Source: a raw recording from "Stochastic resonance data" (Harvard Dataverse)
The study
The authors patch-clamp isolated rabbit sinoatrial node (heart pacemaker) cells in perforated-patch current clamp, image calcium, and inject sine waves or noise of different amplitudes to examine the role of stochastic resonance.

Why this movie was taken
It is one of forty calcium recordings in the collection, not chosen for what it shows; some may be repeat trials on one cell. No current is injected for 0-10 s (frames 1-250, its own baseline); white-noise current, listed amplitude 50 pA, enters through the patch pipette for 10-20 s (frames 251-500). No drug is listed. Top: calcium indicator fluorescence (dye not recorded), grey, fixed contrast, gamma 0.75. Bottom: same field as smoothed dF/F, black 0 to white 1.06, gamma 0.8, relative to each pixel's slowly varying 25th percentile; movement or focus shifts also show here. The whole recording is 500 frames of 40 ms, each averaging 16 camera frames (400 per second, inferred from the voltage trace), binned 2x2, so faster events are blurred. Pixel size is unknown, voltage is not shown, the stack may have been filtered in time, and other cells or debris may be in view. Straight steps or fine grids are probably camera artefacts.

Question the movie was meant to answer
What does the cell's calcium signal do without injected current, and does it differ during noise?

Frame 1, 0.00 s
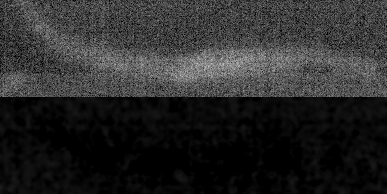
This long, thin, curved cell, tapering toward one end, is a rabbit sinoatrial node pacemaker cell, and it is at or near its low calcium level: indicator fluorescence outlines the cell body, but dF/F is close to zero along its length, with no local release or cell-wide transient. One frame cannot say whether the cell is between beats or not firing at all.

In such cells, other work shows two coupled oscillators. The sarcoplasmic reticulum loads calcium through SERCA and releases it through ryanodine receptors as small local events late in diastole. The sodium-calcium exchanger extrudes that calcium, carrying inward current that, together with HCN and calcium channels, depolarises the membrane to threshold. L-type calcium entry then triggers release throughout the cell, and SERCA and the exchanger restore the low level. When coupling is weak, a cell may show only local releases and no action potentials.

The first 10 s, without injected current, show what this cell does alone. The 50 pA noise then tests whether random voltage fluctuations change that behaviour, perhaps by lifting a subthreshold membrane over threshold. Voltage is not shown, so calcium must stand in for firing. The separate faint patch beside the cell may be another cell or debris.

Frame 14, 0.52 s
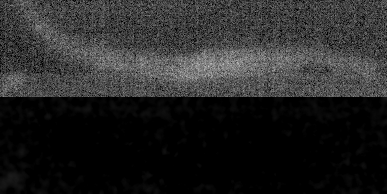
The cell releases calcium spontaneously without injected current, so the opening frame caught a quiet interval before a cell-wide transient. By 0.08 s, calcium rises at separate sites along the cell, strongest at two in the body. Ryanodine receptors there are probably opening in clusters and recruiting neighbours. By 0.16 s calcium is raised along the whole length but unevenly, and by 0.20 s it is high from the arm's tip to the far end. By 0.24 s the stretch between arm and body, which released early, is already dimming while its neighbours stay high.

The scattered start fits diastolic release from several foci. The rise of every region within about 40 ms, including both ends that had been nearly quiet, is too even for fronts from those foci and fits L-type entry during an action potential, though voltage would be needed to confirm it.

Calcium is nearly cleared by 0.36 s and at baseline by 0.44 s, consistent with fast SERCA uptake and sodium-calcium exchange. A small hotspot at 0.36 s lies in the stretch that dimmed early, perhaps a local re-release where receptors recovered first.

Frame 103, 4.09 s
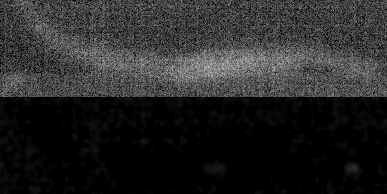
Still without injected current, the cell beats regularly and then drops a beat. Six further cell-wide transients peak at 0.72, 1.24, 1.76, 2.24, 2.81 and 3.29 s, each 0.48 to 0.56 s after the last, so the membrane is probably firing repetitively on its own, with local release before most beats.

The next attempt, due near 3.8 s, stays local. At 3.57 s a focus fires in the arm, with weak activity in the body. By 3.65 s it has split into fronts heading for the tip and the body, and by 3.69 s a stronger release has opened separately between arm and body. That release creeps into the near body by 3.77 s, advancing no more than about 5% of the cell's length per 40 ms frame, while weak foci mid-body fill the gap by 3.85 s. The far end barely responds. Ryanodine receptors recruiting their neighbours can explain all of this, so the membrane probably missed threshold.

Calcium is at baseline by 3.97 s. A local release at 4.01 s, near the earlier arm focus, dies without spreading, and by 4.09 s only two faint ones remain. Receptor refractoriness or incomplete store refilling may limit their spread.

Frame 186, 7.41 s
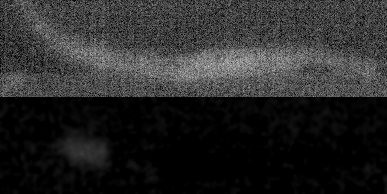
Still without injected current, the cell recovers from its dropped beat and fires six full transients, at 4.29, 4.81, 5.41, 5.97, 6.53 and 7.09 s, so its own rhythm returns at intervals of 0.52 to 0.60 s. The first comes about 1.0 s after the last full beat, close to two cycles, as if one beat were skipped.

The beat at 7.09 s shows local release leading into a probable action potential. A weak release near the arm's junction with the body at 6.85 s fades, then by 6.97 s calcium rises in the arm and several patches of the body, and by 7.01 s the body patches have merged. By 7.05 s nearly the whole cell is high, including regions nearly dark at 7.01 s. Fronts like those at 3.6 s could not fill these gaps so fast, so L-type entry probably joined in, perhaps after sodium-calcium exchange depolarised the membrane.

The arm segment that released early is dim at 7.09 s, suggesting refractory or depleted sites. Calcium falls along the cell together and is nearly cleared by 7.29 s. That same segment then releases again around 7.33 to 7.37 s and is fading by 7.41 s without spreading, consistent with early recovery there while neighbouring sites remain refractory.

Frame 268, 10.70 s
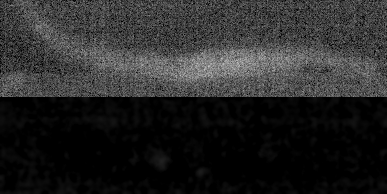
The cell keeps its own rhythm into the noise. Without current it fires full transients at 7.66, 8.22, 8.74, 9.30 and 9.86 s, most led by local release in the arm, its junction with the body or the near body. The first beat during noise peaks at 10.38 s, 0.52 s after the last, so it arrives on schedule.

That beat also starts in the usual way. Receptor clusters open in the arm at 10.18 s. By 10.26 s the arm release has moved toward the tip, and a larger one lies between arm and body. At 10.30 s faint, patchy calcium appears through the body ahead of that front, and by 10.34 to 10.38 s both ends and the body are high. This jump favours L-type entry during an action potential over waves alone.

The early-releasing stretch between arm and body is already dimmer at 10.38 s. Calcium clears by 10.62 s, and a weak release returns near that stretch at 10.70 s, again consistent with early receptor recovery.

Nothing about this beat requires the noise. Its timing and its local-release-first sequence match the beats just before the current began.

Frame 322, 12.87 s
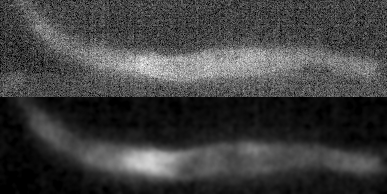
During the noise the cell keeps beating at its earlier pace, but one beat in five is incomplete. Full transients peak at 10.86, 11.86 and 12.38 s, about 0.5 s per cycle. The event at 11.38 s reaches only about half the usual whole-cell level: release starts between arm and body at 11.26 s, spreads slowly both ways, and separate release at the far end peaks at 11.42 s while the mid-body stays low. That resembles patchy local release with little or no action potential drive, like the dropped beat near 3.8 s but stronger.

The 12.38 s beat is high from end to end by 12.34 s, and the stretch between arm and body dims first. Most of the rest clears together, with baseline reached by 12.67 s.

Small release appears in the arm at 12.75 s and grows by 12.79 s while the rest stays dark. By 12.87 s the whole cell has risen moderately, far end included, which a wave from the arm could hardly achieve in 80 ms. An action potential is therefore likely. The early-dimming stretch is now the brightest, perhaps because its receptors and store recovered ahead of their neighbours.

The same local-release-first sequence occurred without noise, so its contribution remains unresolved.

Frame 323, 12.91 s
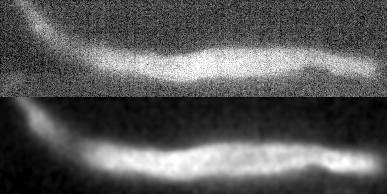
The cell now releases calcium almost in unison, as expected when an action potential opens L-type channels and their calcium triggers ryanodine receptors throughout the cell. In 40 ms the moderate rise at 12.87 s becomes a strong one from the body to the far end, with dF/F near the top of the display range. Calcium waves in ventricular cells travel at roughly 0.03 to 0.12 mm/s (PMC8706945), or only a few micrometres per frame, so a wave from the arm could not have done this. The action potential reading is therefore stronger, though still without voltage.

The stretch that led at 12.87 s no longer stands out, because the rest of the body has caught up. The tapering arm rises less, and its middle segment, which released at 12.79 to 12.83 s, hardly changes, while the arm nearer the body and the tip both rise. Receptors there may still be refractory, or their store partly emptied, after that early release.

Whether the noise advanced this beat remains unresolved.

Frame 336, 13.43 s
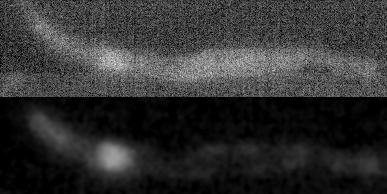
The cell clears its beat and then restarts local release, but this attempt has not become a full transient by 13.43 s. The arm empties first. The body stays high at 12.99 s and falls steeply by 13.07 s, with baseline nearly reached at 13.15 s, as expected of SERCA and exchanger removal once release stops.

By 13.27 s receptor clusters open at two sites, the arm's base and the near part of the body. That arm segment released little in the last beat and quieted earliest, which fits early recovery. By 13.35 s both releases have spread toward each other. At 13.43 s calcium is concentrated in the gap between them, where the two fronts probably met, while weaker release has moved toward the tip.

The body and far end rise only faintly at 13.35 s and do not build further by 13.43 s. This could be weak L-type entry or scattered release while most receptors or stores are still recovering. Noise has therefore not guaranteed synchronous release at each attempt.

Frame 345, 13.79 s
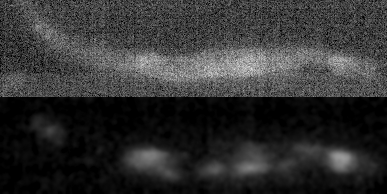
The cell abandons its 13.43 s attempt and, after a short quiet spell, starts again from different sites. The release between arm and body is weaker by 13.47 s and gone by 13.55 s, together with the faint rise in the body and far end, so that attempt ended without cell-wide recruitment.

Receptor clusters at the arm's base reopen by 13.63 s, but their release peaks at 13.67 s and is fading by 13.71 s. Meanwhile, separate foci appear mid-body and near the far end, and by 13.79 s these have grown, along with one in the near body. The dark gaps between them favour several independent calcium release foci over an action potential so far.

The active regions are largely those that stayed weak at 13.43 s, while the stretch that released strongly then is now dark. This complementary pattern fits local refractoriness or store refilling deciding who can fire. Noise might nudge the membrane, but nothing here shows that it set this timing.

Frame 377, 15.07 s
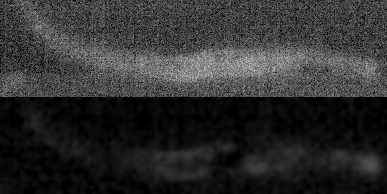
The cell has now gone more than two seconds without a full beat and keeps making small, closely spaced calcium rises instead. The scattered foci of 13.79 s peak at 13.83 s and die by 13.95 s. A brief patchy rise follows at 14.07 s, ending as a small front in the near body that moves toward the arm by 14.19 s. At 14.51 s calcium rises weakly along the whole cell, to about a fifth of a full beat, then breaks up into body, far-end and arm sites and is gone by 14.67 s. At 14.75 s receptor clusters open at two neighbouring sites at the near body, and by 14.83 s a still weaker rise covers most of the cell before ending by 14.91 s.

Such broad, weak recruitment is hard to explain by one spreading wave, so weak L-type entry or near-simultaneous foci are likelier. Incompletely refilled stores or refractory receptors could keep it low, or the membrane may depolarise without reaching threshold.

By 15.07 s faint calcium again runs from arm to far end, with brighter margins in the near body. This could be another failed attempt or the foot of a full transient.

No run of failures like this occurred without current, but one run cannot show that noise caused it.

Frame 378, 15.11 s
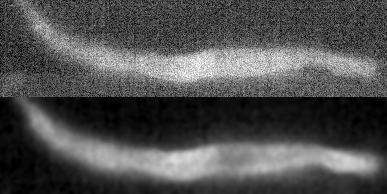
The cell fires its most synchronous release so far: in a single 40 ms frame, calcium goes from faint to high from the arm's tip to the far end, and every region crosses half its peak within about 20 ms, against at least 40 ms in all earlier full beats. No wave could cover that length in one frame, so an action potential probably opened L-type channels everywhere, and their calcium triggered ryanodine receptors along the whole cell. The arm, which lagged at 12.91 s, now rises with the rest, so its receptors and store had probably recovered during the preceding weak events.

The faint rise at 15.07 s was therefore the foot of a full transient. That frame may have averaged in only the start of the upstroke, which would also fit the early signal along the margins as entry beneath the membrane.

Almost no local release came before that foot, unlike most earlier beats, so something other than a spreading calcium focus may have brought the membrane to threshold: injected noise, or HCN and other pacemaker currents. One beat cannot separate these. Release is still uneven, strongest in the near body and weaker mid-body, where a gap at 15.07 s has only partly caught up.

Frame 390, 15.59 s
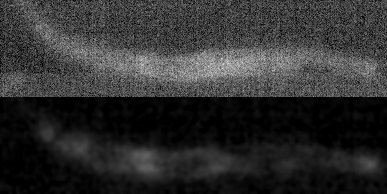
The cell finishes its synchronous beat and, after a brief quiet spell, starts releasing calcium again from scattered sites. The lagging mid-body fills in by 15.19 s, so its receptors were delayed rather than unable to release. Calcium then falls along the whole cell by 15.27 s, lowest at the two ends, and is near baseline by 15.35 s. This more uniform fall fits a release that started almost together, with SERCA and the exchanger then clearing it. Thinner ends may clear faster because they have more membrane per volume.

At 15.51 s one receptor cluster opens between arm and body, the region that often recovers early. By 15.59 s that spot is dimmer than the site just armward of it, suggesting a spreading front, but separate foci in the arm and far end are too distant to be its wave. With faint calcium between them, this could be independent diastolic release or the foot of another action potential, as at 15.07 s. Noise's role remains open.

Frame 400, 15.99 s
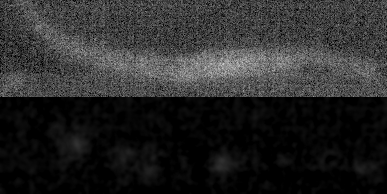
The cell fires a second synchronous beat, then restarts weak diastolic release. The faint, scattered calcium of 15.59 s gives way by 15.63 s to high calcium from the arm's tip to the far end, all regions rising together within one 40 ms frame, so 15.59 s was most likely the foot of an action potential with L-type entry recruiting receptors everywhere. Local release before that foot was very weak, as at 15.11 s.

Calcium has begun falling by 15.71 s, is faint by 15.79 s and is near baseline by 15.87 s, as SERCA and the exchanger remove it. A mid-body band rises less than its neighbours, and calcium lingers longest near there. The nucleus, which calcium enters and leaves by diffusion, could explain this better than delayed receptors, but it is not marked here.

By 15.99 s weak releases return in the arm, between arm and body, and mid-body. Their recurrence suggests receptor clusters that recover early or are easily triggered. This second synchronous beat, about 0.5 s after the last, suggests repetitive firing, but does not show that noise drives it.

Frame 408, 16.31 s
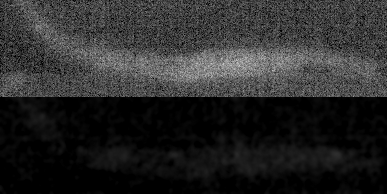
The cell's diastolic releases lead this time to a reduced beat: calcium rises along the whole cell but peaks at less than half the level of the previous two. By 16.03 s foci in the arm, between arm and body, in the near body and at the far end have strengthened, with dark gaps between them. By 16.11 s faint calcium fills those gaps, and by 16.15 to 16.19 s it is moderately raised nearly everywhere. The far end rises along with the rest, so L-type entry probably took part, but it recruited fewer receptors or met emptier stores.

The focus between arm and body meanwhile moves armward, and release in the arm spreads both ways. The places they leave are dimmer than their surroundings at 16.19 s, so receptors there were probably refractory or their stores partly emptied. Widespread early release, leaving many sites unready at once, could explain the low amplitude; so could a weaker or slower depolarisation.

Calcium falls along the whole cell by 16.27 s and is near baseline at 16.31 s. The event follows the last beat by about 0.5 s, so the pace is kept although the strength is not.

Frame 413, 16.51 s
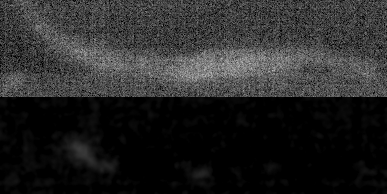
The cell finishes clearing its beat, rests briefly, then begins local diastolic release again at the base of the arm. The faint calcium left at 16.31 s is nearly gone by 16.35 s, and the cell stays close to baseline through 16.47 s, so SERCA and the exchanger have probably completed removal while receptors recover and the store refills.

By 16.51 s, receptor clusters have opened along a stretch of the arm's base, with a weaker site mid-body. The arm release appears within one frame and is already elongated along the cell, so neighbouring clusters may have opened nearly together or recruited one another quickly. The rest of the body remains dark, which argues against an action potential so far.

Local release has returned roughly 0.3 to 0.4 s after the peak of each of the last three beats. That repeatability fits a recovery process setting the earliest restart, though noise could still influence when the membrane reaches threshold.

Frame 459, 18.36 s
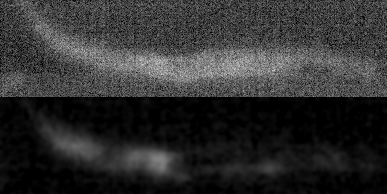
The cell regains full beats and returns to starting them locally. The arm release of 16.51 s grows and leads into a full transient at 16.67 s, and another follows at 17.23 s, again after arm and near-body release. A third is slower to come: receptors between arm and body stay active from 17.68 to 17.80 s without recruiting the rest, and the cell-wide rise appears only at 17.84 s, peaking at 17.88 s.

At 17.84 s calcium is raised from arm to far end and is brighter along the margins of parts of the body than inside. This fits L-type entry and release beneath the membrane during a probable action potential, though a mid-body nucleus filling late could look similar. The interior has filled by 17.92 s. Meanwhile the stretch between arm and body stays low as its neighbours peak, so its receptors were probably refractory or its store partly emptied by the long early release. The cell is nearly clear by 18.08 s.

Faint release returns in that same stretch and the arm by 18.24 s, about 0.35 s after the peak, and is moderate there by 18.36 s, ending sharply at the near body. Faint calcium farther along the body could be an action potential's foot or separate foci.

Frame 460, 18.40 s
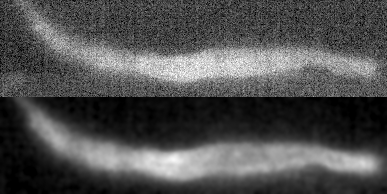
The cell turns its local release into another full beat within one 40 ms frame, with calcium jumping from faint or near baseline to high through the body to the far end, and in the arm's tip. The front ending at the near body could not have covered that distance, so an action potential probably opened L-type channels and recruited ryanodine receptors throughout. The faint body calcium at 18.36 s was therefore probably its foot.

Calcium is now highest at and just past the front's former edge, so receptors there could release strongly, perhaps with calcium from the front adding to L-type entry. Mid-body rises less, as in earlier beats, which fits later release in the interior or a nucleus filling by diffusion.

This upstroke follows the previous one by about 0.55 s, close to the intervals near 16 s. Local release came first but was weak until 18.36 s, the same frame as the foot, so noise or pacemaker currents may have supplied much of the final depolarisation.

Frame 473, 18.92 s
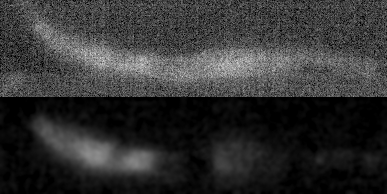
The cell clears its beat and restarts diastolic release from places where calcium fell early, the clearest support so far for local recovery setting where release restarts. At 18.48 s calcium peaks along the whole cell, highest in the near body. By 18.56 s the arm's mid-portion is already low and there is a shallower dip between arm and body, while the near body stays high. SERCA and the exchanger bring the cell to baseline by 18.76 s.

At 18.84 s receptor clusters open at or close to those two places, about 0.35 s after the peak. By 18.92 s the arm release has spread both ways, and the other has moved armward, so the two are converging. The near body, which released most and longest, remains almost dark, probably because its receptors are refractory or its store is refilling.

Weak mid-body calcium beyond that dark gap must be a separate focus or an action potential's foot. Noise could affect the timing, but this spatial pattern looks intrinsic.

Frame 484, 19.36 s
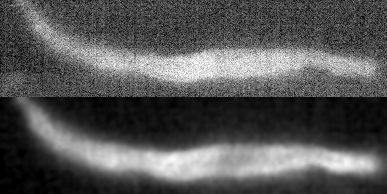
The cell lets one attempt die, rests, then fires another beat in unison with little local release beforehand. By 19.00 s the strong arm release has mostly collapsed, leaving weak activity at the arm's tip and just inside the near body, where the front probably stalled. Small separate sites in the body and far end at 19.04 to 19.08 s also fade, so the mid-body calcium at 18.92 s was local release rather than an action potential's foot.

The cell is at baseline by 19.16 s, with only faint, brief spots through 19.28 s. At 19.32 s calcium rises faintly along the entire cell at once, and by 19.36 s it is high from tip to far end, so an action potential probably recruited receptors everywhere. About 0.9 s after the last full peak, receptors and stores had probably recovered, which explains the lack of a dark stretch; only mid-body is slightly lower.

Because strong release did not immediately precede it, this beat, like those at 15.11 and 15.63 s, is a good candidate for noise reaching threshold, though HCN and other pacemaker currents could do the same.

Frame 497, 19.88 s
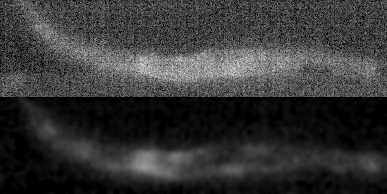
The cell clears its synchronous beat and, about half a second after that upstroke, is probably starting another. Calcium peaks at 19.40 s as the lower mid-body partly catches up. It then falls along the whole cell, earliest in the arm, and nears baseline by 19.64 s through SERCA and exchanger removal.

A small body release at 19.72 s dies without recruiting neighbours. At 19.80 to 19.84 s receptor clusters open weakly at two nearby sites around the junction of arm and body, and by 19.88 s release there is moderate. In that same frame weak calcium extends to both ends, partly along the mid-body margins. No local front could have done this in 40 ms, so it is probably an action potential's foot.

That junction was only slightly dimmer during the last beat, so easily triggered receptors may matter there alongside early recovery. Local release again comes first, but it is fainter and briefer than before most beats without current, so it may have contributed less to reaching threshold. Noise or pacemaker currents could have supplied the rest.

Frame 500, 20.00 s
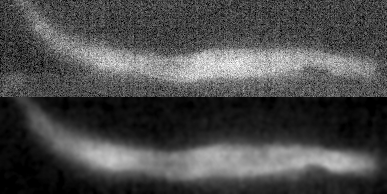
The cell turns its junction release into another full beat, and the recording ends as calcium starts to fall. Between 19.88 and 19.92 s calcium jumps from faint to high from the arm's tip to the far end. This supports the earlier calcium as the foot of a transient, most likely an action potential opening L-type channels and recruiting ryanodine receptors throughout.

The margin-first pattern of 19.88 s has almost gone by 19.92 s, when mid-body is nearly even across its width. That is consistent with entry and release beneath the membrane spreading inward within a frame. By 20.00 s calcium falls earliest in the arm's outer part and at the junction where release began. Receptors that opened first have probably closed first or emptied their local store, so that stretch may also recover first.

This upstroke comes about 0.55 s after the last, within the range of intervals seen without current. The cell therefore ends the noise beating at its own pace. In this beat, as in four others since 15 s, the upstroke is nearly simultaneous along the cell, which none of the beats without current achieved.

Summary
This sinoatrial cell beats spontaneously. Ryanodine receptor clusters release calcium locally; sodium-calcium exchange probably turns that into depolarisation. L-type entry during an action potential then recruits release throughout the cell, and SERCA and the exchanger clear it, though voltage and transport were not recorded. Without current, full transients come every 0.48 to 0.60 s, except one attempt at 3.57 to 3.85 s that stayed local and left 1.0 s between full beats. Noise did not interrupt this: the first beat, at 10.38 s, came on schedule, and beats continued about every 0.5 s to 12.91 s, with a patchy half-strength one at 11.38 s. Then five attempts (13.39, 13.83, 14.07, 14.51 and 14.83 s) stayed local or weak. Synchronous beats returned at 15.15 and 15.67 s, followed by a reduced one at 16.19 s, full ones at 16.67, 17.23, 17.88 and 18.44 s, another failed attempt near 18.9 s, and beats at 19.40 and 19.96 s.

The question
Partly answered. Without current the cell fires 18 full transients in 10 s, plus one failed attempt. During noise it fires 13 full ones, two reduced ones (11.38 and 16.19 s), and six local or weak attempts. The median interval between full beats is the same, about 0.56 s, but the longest gap grows from 1.0 to 2.2 s. Noise therefore did not raise the rate here; rhythm and strength were less regular. What also changed, only after the 2.2 s lapse, is how some beats start. At 15.15, 15.67, 18.44, 19.40 and 19.96 s all regions rise within about 20 ms after little local release, while no beat before noise was tighter than 40 ms. Noise depolarising the membrane directly would do this, but so could rested stores: in another recording of what looks like the same cell (611), a full beat before any current was equally synchronous. That recording also had only that one full beat in its 10 s baseline, so this cell's own activity drifts widely between recordings. One trial without a sham period cannot separate noise from drift.

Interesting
First, local release persists through dropped beats (3.57 to 3.85, 13.27 to 14.83, 18.84 to 19.08 s). Early, asynchronous release may leave receptors refractory or stores depleted, or the membrane may simply miss threshold. I am confident of the association, not the cause. Simultaneous voltage and store-calcium imaging would separate these.

Second, the arm and its junction with the body often release first and are dim during the following beat (7.09, 16.19, 17.88 s). This stretch may recover early or have more excitable receptors. Recurrence is clear; the mechanism is a guess. Other work on rabbit cells ties the timing of local release to store refilling as well as chance receptor opening (PMC3695077). Test it by mapping ryanodine receptors and SERCA in the same cell and measuring local recovery after paced beats.

Third, parts of the body sometimes brighten at the margins before the interior (15.07, 17.84, 19.88 s), evening out within one or two frames. It could be subsurface entry followed by inward spread, or slow nuclear filling. Confidence is low, since the contrast is small and movement could contribute. Confocal line scans with membrane and nuclear dyes would distinguish them.

